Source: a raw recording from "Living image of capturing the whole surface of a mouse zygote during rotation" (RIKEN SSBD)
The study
A methods demonstration in which a mouse zygote is to be turned under a light microscope so that a camera can view its surface from different sides. The drive is a micro-scale rotational flow of liquid (inferred from the related paper's title), so any turning is imposed, not the cell's own movement.

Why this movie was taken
To demonstrate the method on a living one-cell mouse embryo (strain and age unknown); the deposit's other video is a test with an opaque 90 µm bead. Colour-camera light microscopy, listed as brightfield microscope with darkfield contrast. No label is recorded; the sepia tint reports no marker. The zygote is the round object near the centre; the large bright structure it overlaps is apparatus, probably a channel end in a fluidic chip (inferred). There are 181 consecutive frames. Timing is uncertain: 16.67 ms per frame in the archive (3.0 s in all), but 30 frames/s in the file (6.0 s). Flow rate and flow onset are unknown. The listed pixel size is doubtful, so sizes should not be measured. The view is a fixed crop enlarged 2x, unstabilised, with some saturated highlights. Frames 101, 102 and 115 (counting from 1) nearly duplicate the preceding frame, probably a video artefact.

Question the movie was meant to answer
How do the zygote's orientation and position change under the imposed flow, and which parts of its surface come into view?

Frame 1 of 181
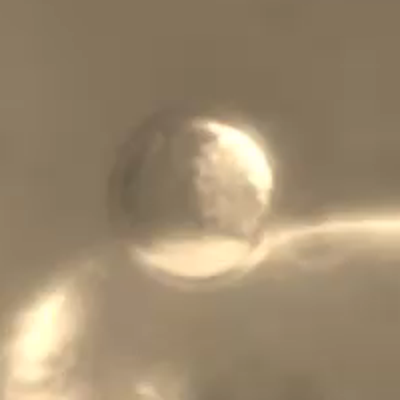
The mouse zygote is a single large cell, normally enclosed in the zona pellucida, an elastic glycoprotein shell. A fluid-filled perivitelline space separates the two and usually holds the polar bodies, the small products of meiosis. These bodies and the pronuclei break the symmetry of an otherwise nearly spherical cell, so they could serve as landmarks of its orientation. A zygote has no cilia or flagella to swim with; the experiment asks whether liquid circulating around it can apply enough viscous shear to turn it and expose hidden surface, ideally without carrying it away or deforming it.

Here the zygote is round and shows no cleavage furrow or obvious collapse, consistent with an intact one-cell embryo, though shape alone does not prove viability. A thin, pale border outside its lower edge may be the zona, but cell membrane and shell cannot be separated securely. One side carries an irregular, mottled patch, possibly cytoplasmic or surface texture, which is a provisional landmark for rotation. The smooth bright cap below is probably apparatus light refracted through the transparent embryo, so I would not call it a cell structure. No polar body or pronucleus is identifiable, and one frame cannot show whether the zygote is already turning.

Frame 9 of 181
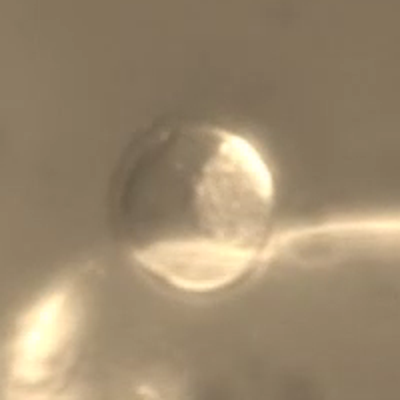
The zygote is being carried slightly toward the apparatus and probably turned by the surrounding liquid. Its whole outline sinks by about a twentieth of its diameter while the apparatus edge stays fixed, so the embryo itself has moved. It stays round, so the flow causes no visible deformation.

The mottled patch stays on the same side, but the coarse notches along its border give way to finer granules, and small bright specks appear in the darker half. This could be new surface or cytoplasm turning into view. Much of the gain in detail is not biological, however: the empty background also grows sharper over these frames, as the start of a compressed video would, so I cannot give an axis or angle. Eight frames last under 0.3 s on either clock, probably too short for the zygote to reorganise its own cytoplasm this much.

The patch now looks a poorer landmark than I suggested: its side is probably set largely by lighting, and its texture is the better report of turning.

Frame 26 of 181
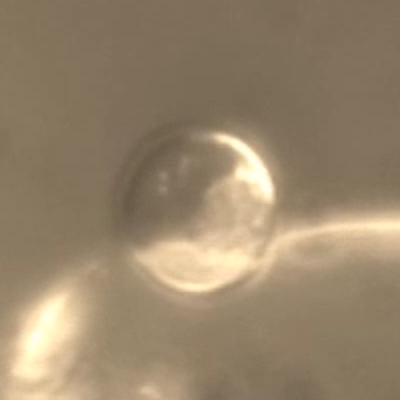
The zygote is turning under the imposed flow, and the evidence is now firmer. A small group of bright specks in its darker half travels from near the upper rim toward the middle while the outline stays nearly in place. A focus change alone would not carry them this way. Seventeen frames last under 0.6 s on either clock, and cytoplasmic streaming in mouse zygotes is far slower, so viscous shear turning the embryo is the likelier cause.

The specks move unequally and their spacing opens, as expected when features swing from the foreshortened rim toward the face of a sphere. The axis probably lies largely across the view, but which face they ride on is unclear. They could be cytoplasmic granules or material on the zona, so I cannot say whether cell and shell turn together.

The zygote also dips slightly and rises back, remaining round: it turns with little net drift. The bright patch keeps its side while its border is reshaped, supporting lighting as the cause of its position.

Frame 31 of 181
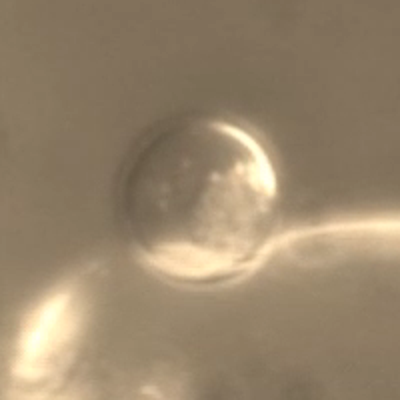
The zygote keeps turning, now while the flow lifts it slightly away from the apparatus. The pair of specks in its darker half moves steadily downward as the whole outline rises by roughly a twentieth of its diameter. Drift would carry both the same way, so this opposition strengthens the case for rotation. The pair also dims, probably as it turns out of focus or out of the oblique light.

Granules along the border of the bright patch sharpen but do not share this descent; they roughly keep pace with the rising cell. They may lie nearer the rotation axis or at another depth, so I still cannot fix the axis or assign either group to cytoplasm or zona.

The bright lower cap thins as the zygote rises, supporting refracted apparatus light rather than cell structure. The cell stays round, so this flow turns and displaces it without visible strain. Its small vertical excursions suggest that the circulating liquid does not hold it perfectly still.

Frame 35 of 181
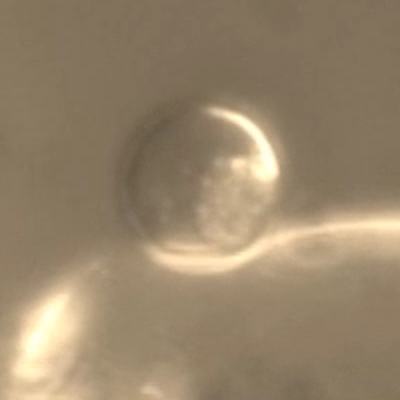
The flow is still turning the zygote while carrying it further from the apparatus. Its outline rises fairly steadily, by just under a tenth of its diameter, while the specks in its darker half keep descending. Relative to the embryo they cross roughly a sixth of its diameter in four frames. If they sit near the surface of a rigid sphere, that is a turn of very roughly 20°. The rise and the turn probably come from one uneven flow, which applies a net drag as well as a torque.

The specks fade as they descend, so they are becoming weaker landmarks. One granule at the inner corner of the bright patch keeps pace with the rising cell, but its brighter neighbour nearer the rim lags by about a twentieth of the diameter, so parts of the patch share the descent weakly. Unequal speeds of this kind fit features at different distances from the axis. The patch gains a rounded lower edge, but I would not call it a pronucleus: it is too large, and its border is reshaped within a few frames.

The embryo stays round as the refracted cap narrows to a band, so translation is now clearly accompanying rotation.

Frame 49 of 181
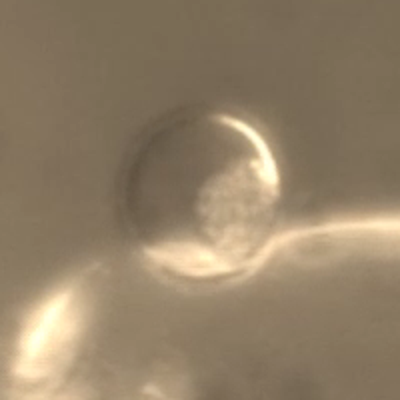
The flow has reversed the zygote's drift: the embryo rises slightly further until about frame 40, then sinks back toward the apparatus by just under a tenth of its diameter. The refracted cap broadens again as it comes down. The rise at frame 35 was therefore one phase of a back-and-forth excursion, not the start of escape. A small orbit in the circulating liquid or an unsteady drive could produce this, and I cannot separate them.

Turning continues at first, since the specks in the darker half still descend while the cell rises, then fade out near the lower rim by about frame 42. They have probably rotated out of focus or out of favourable light. The inner border of the bright patch then takes over the same motion, sliding down within the cell by roughly a sixth of its diameter between frames 36 and 49. A few bright granules sharpen inside the patch at frames 43 to 45 and soon blur. No single granule can be followed through the blur, but a border that descends faster than the sinking cell makes continued rotation likely.

The zygote remains round, with no lasting strain visible.

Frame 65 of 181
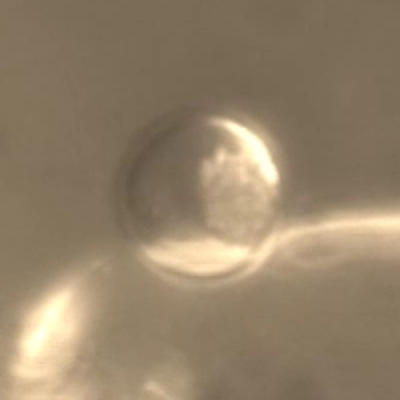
The flow turns the zygote on after its specks have disappeared, while the embryo settles closer to the apparatus. It sinks by about a twentieth of its diameter until about frame 58 and then stays near that height: its small rise afterwards is matched by the apparatus edge, so it is probably a shift of the view and not a second lift. The cell is still held within a limited region.

Its orientation has changed meanwhile. The patch's upper border climbs within the cell, and a granule at its inner corner can be followed upward by nearly a fifth of the diameter from frame 57 to 65. The patch's lower end has drawn up from the rim, and the refracted cap runs more continuously beneath it. The patch's shape therefore depends on which cytoplasm or surface faces the oblique light as well as on the lighting itself, though a depth change could contribute.

A faint speck also enters low in the darker half at about frame 63 and starts to climb. Both motions oppose the earlier descent, as near and far faces of a turning sphere would, although a reversal of the turning is not yet excluded.

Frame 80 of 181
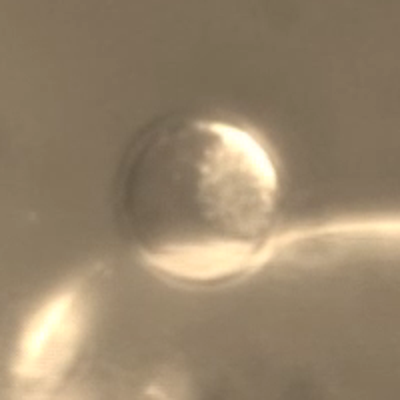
The flow is turning the zygote nearly in place, and its rotation past the earlier fade-out is now well supported. Faint specks in the darker half climb from below the middle toward the upper rim, crossing roughly 40 percent of the diameter from about frame 67 to frame 80, while the outline barely shifts relative to the apparatus. They slow as they near the rim, as features foreshortened at the edge of a sphere should.

Their climb is opposite to the descent seen up to frame 42, and at mid-cell about as fast. The simplest reading is steady rotation about an axis lying largely across the view, with specks seen through the translucent embryo on its other face. They may even be the same specks returning, but the gap in tracking leaves a reversal of the turning possible.

The granular border of the bright patch also rises, closing the dark gap beneath the bright rim by about frame 70. This fits the same turn, bringing different surface or cytoplasm into the oblique light. The cell stays round.

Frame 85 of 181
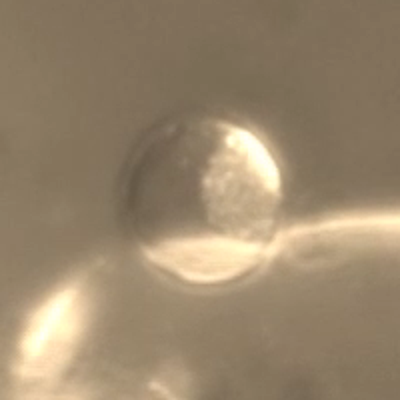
The flow keeps turning the zygote in the same sense, with no sign of reversal. The faint specks in its darker half go on climbing, the most distinct one by roughly a tenth of a diameter, while the upper outline barely moves. Others are already close to the upper rim, where foreshortening should hide further travel.

The bright patch is being remodelled by the same turn. Darker material spreads along the upper rim and cuts back the bright crescent, while the patch's lower end reaches nearer the refracted cap. Its granules sharpen at frames 84 and 85, so surface or cortical cytoplasm has probably swung into better focus or light, though a small depth change could do the same. The smoother, rounded border is still not evidence of a pronucleus.

The slight sideways shift is partly shared by the apparatus, so it is not clearly drift. The slightly thicker cap suggests only a small approach to the apparatus, and the cell remains round.

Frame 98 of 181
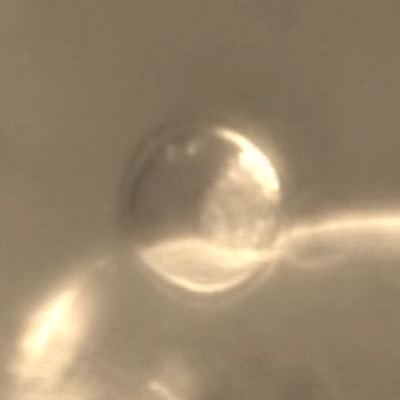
The zygote carries its landmarks over the top and onto the other face, as steady rotation predicts. The leading speck in the darker half stops climbing at about frames 84 to 86, lingers near the upper rim, and by frame 94 is slowly descending; it can be followed through this crossing without a break. A second speck nearer the bright patch climbs until about frame 94. By frame 98 the two form a sharper, brighter pair below the rim. A reversal of the turning could also send specks back down, but two specks that turn over at different times and change from faint to crisp favour passage to the other face.

This pair, and the mottled texture beside it, closely match frame 21. One revolution therefore takes about 77 frames, 1.3 or 2.6 s on the two clocks. Speck identity through the dark interval between frames 42 and 63 is still unproven.

The patch's upper border also retreats downward, opening a dark wedge beneath the bright rim, consistent with different surface or cytoplasm reaching the oblique light. The zygote ends only a few percent of its diameter nearer the apparatus and stays round.

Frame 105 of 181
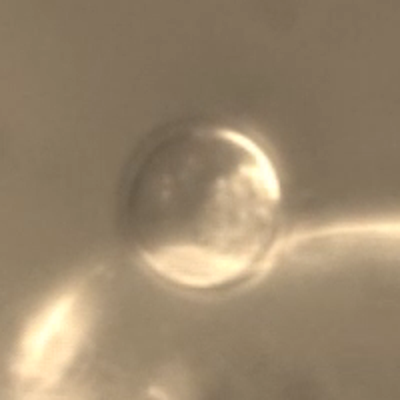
The flow keeps rolling the zygote in the same sense, carrying the speck pair down across the face of its darker half. The lower speck descends about a quarter of the cell's diameter and its partner roughly half that, while the upper rim stays in place. Their opening spacing and later dimming repeat the behaviour around frames 26 to 31, so they are more likely the same specks returning than new ones, and a reversal looks less likely. If the lower speck lies near the surface, it has turned very roughly 30° in seven frames, which agrees with one revolution per 75 to 85 frames.

The patch's upper border retreats further from the bright rim, and granules sharpen along it by frames 104 and 105, so different cytoplasm or surface is probably reaching the light.

The refracted cap thins, but the apparatus edge also shifts slightly, so this is not clear evidence of drift. The cell stays round.

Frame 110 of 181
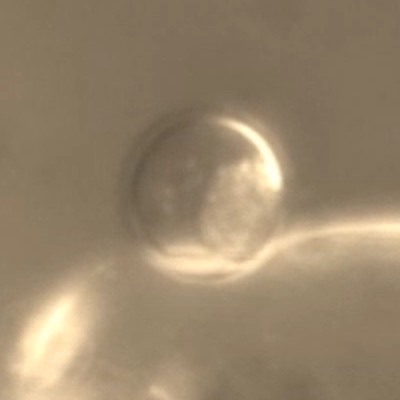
The flow is again lifting the zygote away from the apparatus while rolling it in the same sense, and the state described near frames 31 to 35 has returned. The outline rises by nearly a tenth of its diameter, mostly after frame 106, against a steady apparatus edge, yet the lower specks keep descending. Relative to the cell they cross roughly a sixth of its diameter, a turn of very roughly 20° if they lie near the surface. The upper speck hardly moves against the apparatus, so it too falls behind the rising cell.

The specks dim, the granules atop the bright patch rise almost with the cell, the brighter one lagging by about a twentieth of the diameter, and the patch regains its rounded lower edge. Specks and patch texture both match the view about 77 frames earlier, so the same face has very probably returned. The lift comes back at the same stage of the turn, which suggests that the two are linked, although a drive pulsing once per turn could produce the same timing. The cell stays round as the refracted cap narrows.

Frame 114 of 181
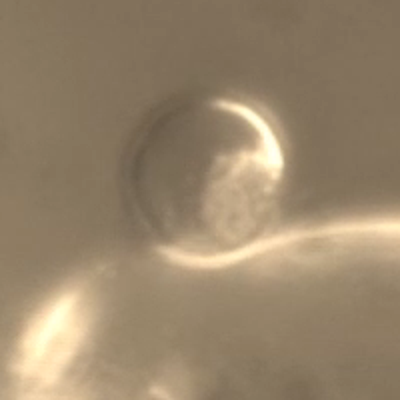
The flow is still rolling the zygote in the same sense while lifting it further from the apparatus, so the phase seen around frames 35 to 40 is recurring. The outline rises by about another tenth of its diameter against a steady apparatus edge, yet the faint specks in the darker half move down. Relative to the cell they descend by nearly a fifth of its diameter, almost fading out by frame 114, about 75 frames after the earlier fade. That supports the estimated turning period and makes some link between lift and rotation more plausible, though a pulsing drive could still set both.

A bright granule atop the patch stands out at frame 112, then merges into a band by frame 114, as mottling sharpens lower in the patch. Different surface or cytoplasm has probably turned into focus or light. The ring-like mottling is too brief and indistinct to call a pronucleus. The cell stays round as the cap shrinks to one thin band.

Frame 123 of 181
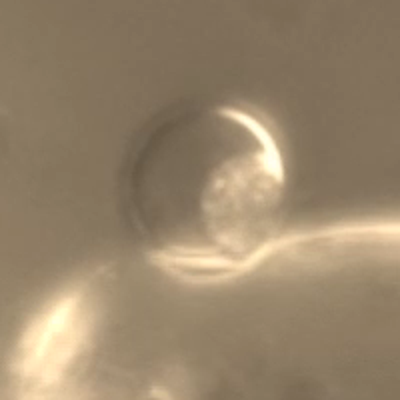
The flow has reversed the zygote's drift again, carrying the embryo back toward the apparatus much as it did after frame 40. From frame 114 to 123 its outline sinks fairly steadily, by about a twentieth of its diameter, while the apparatus edge moves far less. This turnaround comes roughly 75 frames after the earlier one, so the drift probably repeats with the turn. A slightly off-centre or non-spherical embryo would do this, though a periodic drive remains possible.

Turning continues, but now only the patch reports it. The last faint streaks in the lower dark half disappear by about frame 119, while the patch's inner border slides down within the cell. Granules stand out at frame 117, blur by 119 to 120, and a different set sharpens by 121 to 123. This second set repeats the arrangement seen at frames 43 to 45, so the same cytoplasm or surface has probably come back into the light after a full revolution of about 78 frames. None can be followed across the blur, so the turn is timed by this return and not by a tracked angle.

The embryo stays round as the refracted cap widens and splits into bands.

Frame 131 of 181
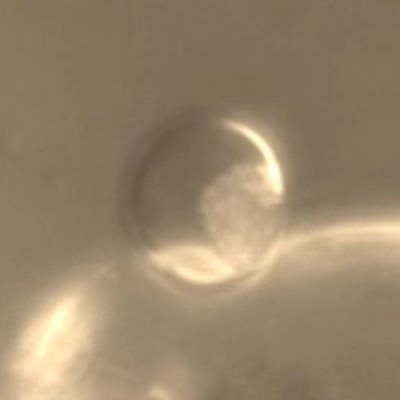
The flow keeps carrying the zygote back toward the apparatus, continuing the sink that began near frame 114. Its outline descends fairly steadily by another eight percent or so of its diameter, while the apparatus edge barely moves. The embryo was also still sinking at the matching stage one estimated turn earlier, around frames 49 to 57, so the drift is again repeating with the turn.

Rotation is reported by recurrence here, since no feature can be tracked. The granules marking the patch at frame 123 blur by the next frame, others appear along its border at frame 130, and these soften by 131. Small focus changes could contribute to such turnover, but the whole patch at frame 127 closely repeats frame 49, one revolution of about 78 frames before. The darker half offers no trackable speck, as expected if the landmark face is turned away.

The cap's bands merge into one lens-shaped glow as the embryo approaches, consistent with refracted apparatus light. A faint pale line below it may be zona, though refraction could also produce it. The cell stays round.

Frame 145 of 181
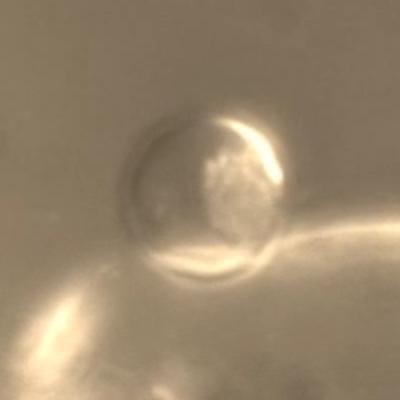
The flow keeps rolling the zygote in the same sense, now with little change of height. The embryo sinks very slightly until about frame 136, then lifts by only two to four percent of its diameter, part of it shared with the apparatus edge. The earlier sink levelled off near frame 58, so the height again repeats about one turn later, though a periodic drive could still set it.

The cell's appearance also returns to that of frame 65, about 80 frames before. The patch's upper border climbs about a tenth of a diameter toward the bright rim, its lower end draws up, and the refracted cap runs more continuously beneath it. Granules along the border sharpen from about frame 136.

Faint specks reappear low in the darker half by frame 143 and climb by about a tenth of the diameter by frame 145, as they did from about frame 63. They are probably the same specks seen through the translucent embryo on its other face, returning after about 80 frames. The cell stays round.

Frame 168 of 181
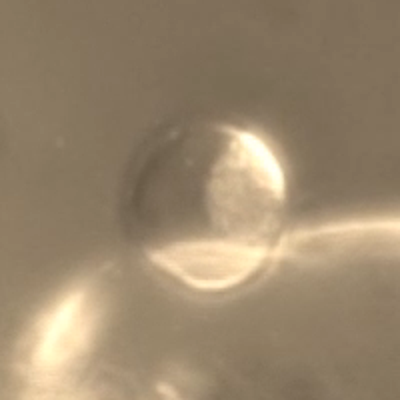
The flow has rolled the zygote through another large part of a turn in the same sense, again nearly in place. The faint specks low in its darker half climb past the middle and reach the upper rim by about frame 164, crossing roughly half of the diameter and slowing as foreshortening predicts. A second speck, nearer the bright patch, follows later: it climbs from about frame 155 and is still well below the rim at frame 168. The first has therefore reached the top, where it is probably passing to the other face, but the group as a whole has not yet crossed and no new descent is visible. Frames 85 to 87 showed the same arrangement.

Coarse granules stand out atop the bright patch at frame 153, then blur as the bright crescent thickens. By frame 168 a dark wedge is reopening beside it, so the textures also recur, roughly 80 frames after the last pass.

The embryo sinks about a twentieth of its diameter after frame 160, again at a similar stage of the turn. The cap deepens into a bowl, but the outline stays round, so this is probably refraction rather than deformation.

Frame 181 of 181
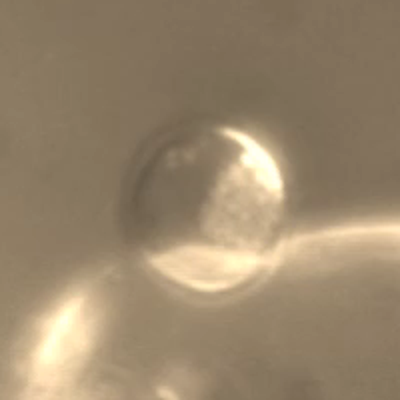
The flow carries the zygote's landmarks over the top once more, now with a visible descent. The lower of the two specks keeps climbing until about frame 175, while the upper one slowly leaves the rim. The specks then descend together as a small clump, by nearly a tenth of the diameter by frame 181, while the outline sinks only very slightly. This third descent follows the last by about 82 frames, and specks and patch texture return together, making steady rolling far likelier than a reversing drive. The turn has slowed slightly, from about 77 frames one revolution earlier.

Granules flare in the bright patch at frames 170 to 172 and fade, then its upper border retreats and the dark wedge opens, as around frames 90 to 98.

The movie thus spans probably a little over two turns, with small recurring excursions and no large lasting drift or deformation. Such turning should present most of the surface, leaving regions near the axis foreshortened. The specks remain too poorly resolved to call polar bodies, and cell and zona cannot be shown to turn together.

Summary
A mouse zygote cannot swim, so circulating liquid supplied the torque: viscous shear on its outer surface, probably the zona, rolled it nearly in place. Specks moved down one face by frame 26 (0.4 or 0.8 s on the two clocks) and faded by about frame 42 (0.7 or 1.4 s). Faint specks then climbed from about frame 63 to 85 (1.0–1.4 or 2.1–2.8 s), probably seen through the translucent embryo on its other face. Descents recurred near frame 98 (1.6 or 3.2 s) and by frame 181 (3.0 or 6.0 s). The likeliest account is a little over two turns in one sense. Each revolution brought back nearly the same view, after about 77 frames at first and about 82 by the end (1.3–1.4 or 2.6–2.7 s), so turning slowed slightly.

Drag also moved the embryo toward and away from the apparatus by up to roughly a fifth of its diameter. Lifts peaked near frames 40 and 115, and the closest approaches came near frames 16–20, 94–100 and 178. The zygote remained round, with no cleavage or visible collapse. Recovery and viability were not tested.

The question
Partly answered. The zygote very probably rolls continuously about an axis lying largely across the view. Specks descend over one face (frames 26–42, 98–114, 175–181) and climb on the other (63–94, 143–175). They cross mid-cell at similar speed in both directions, about half a turn apart, as one steady rotation predicts. Position changes are limited and mostly reversible. The embryo ends within a few percent of its diameter of its starting height, and of its height one turn earlier. The apparatus also shifts in the view, so part of the apparent sideways drift is probably not the embryo's.

Opposite faces should alternate toward the camera, while regions near the axis stay foreshortened. Which anatomical regions appeared cannot be named: no polar body or pronucleus is identifiable, and near and far faces are inferred. No speck is seen through the interval when the landmark face is turned away, axis and angles are approximate, and no flow-off control is shown.

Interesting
1. *Drift recurs with rotation.* The embryo makes one main lift per turn, and matching stages are about 75–82 frames apart. An off-centre mass or slightly non-spherical embryo could wobble once per turn, but a pulsing drive or orbit could do the same. The recurrence is fairly secure over two cycles; its cause is not. Vary the drive and compare embryos with smooth beads.

2. *Specks and cytoplasmic texture return together.* The speck group and the mottled patch come back within about half a frame of each other, a few degrees at most per turn. This suggests material held fixed in the zona, cortex or perivitelline space, turning with whatever the patch shows. Polar-body fragments are only a guess. Confidence is high for recurrence, moderate that these are the same specks, and low for what they are. Focal sectioning with DNA, membrane and zona dyes would test this.

3. *No visible strain, but coupling only partly constrained.* The cell stays round, so any shear-induced deformation is too small to see here. Perivitelline fluid could transmit rotation while cushioning the cell, or let the cell lag behind its shell. If the specks lie on the zona and the patch is cytoplasm, their joint return leaves little room for lag, but neither layer is identified. Label both layers differently, track their angles, then culture rotated and control embryos to blastocyst.

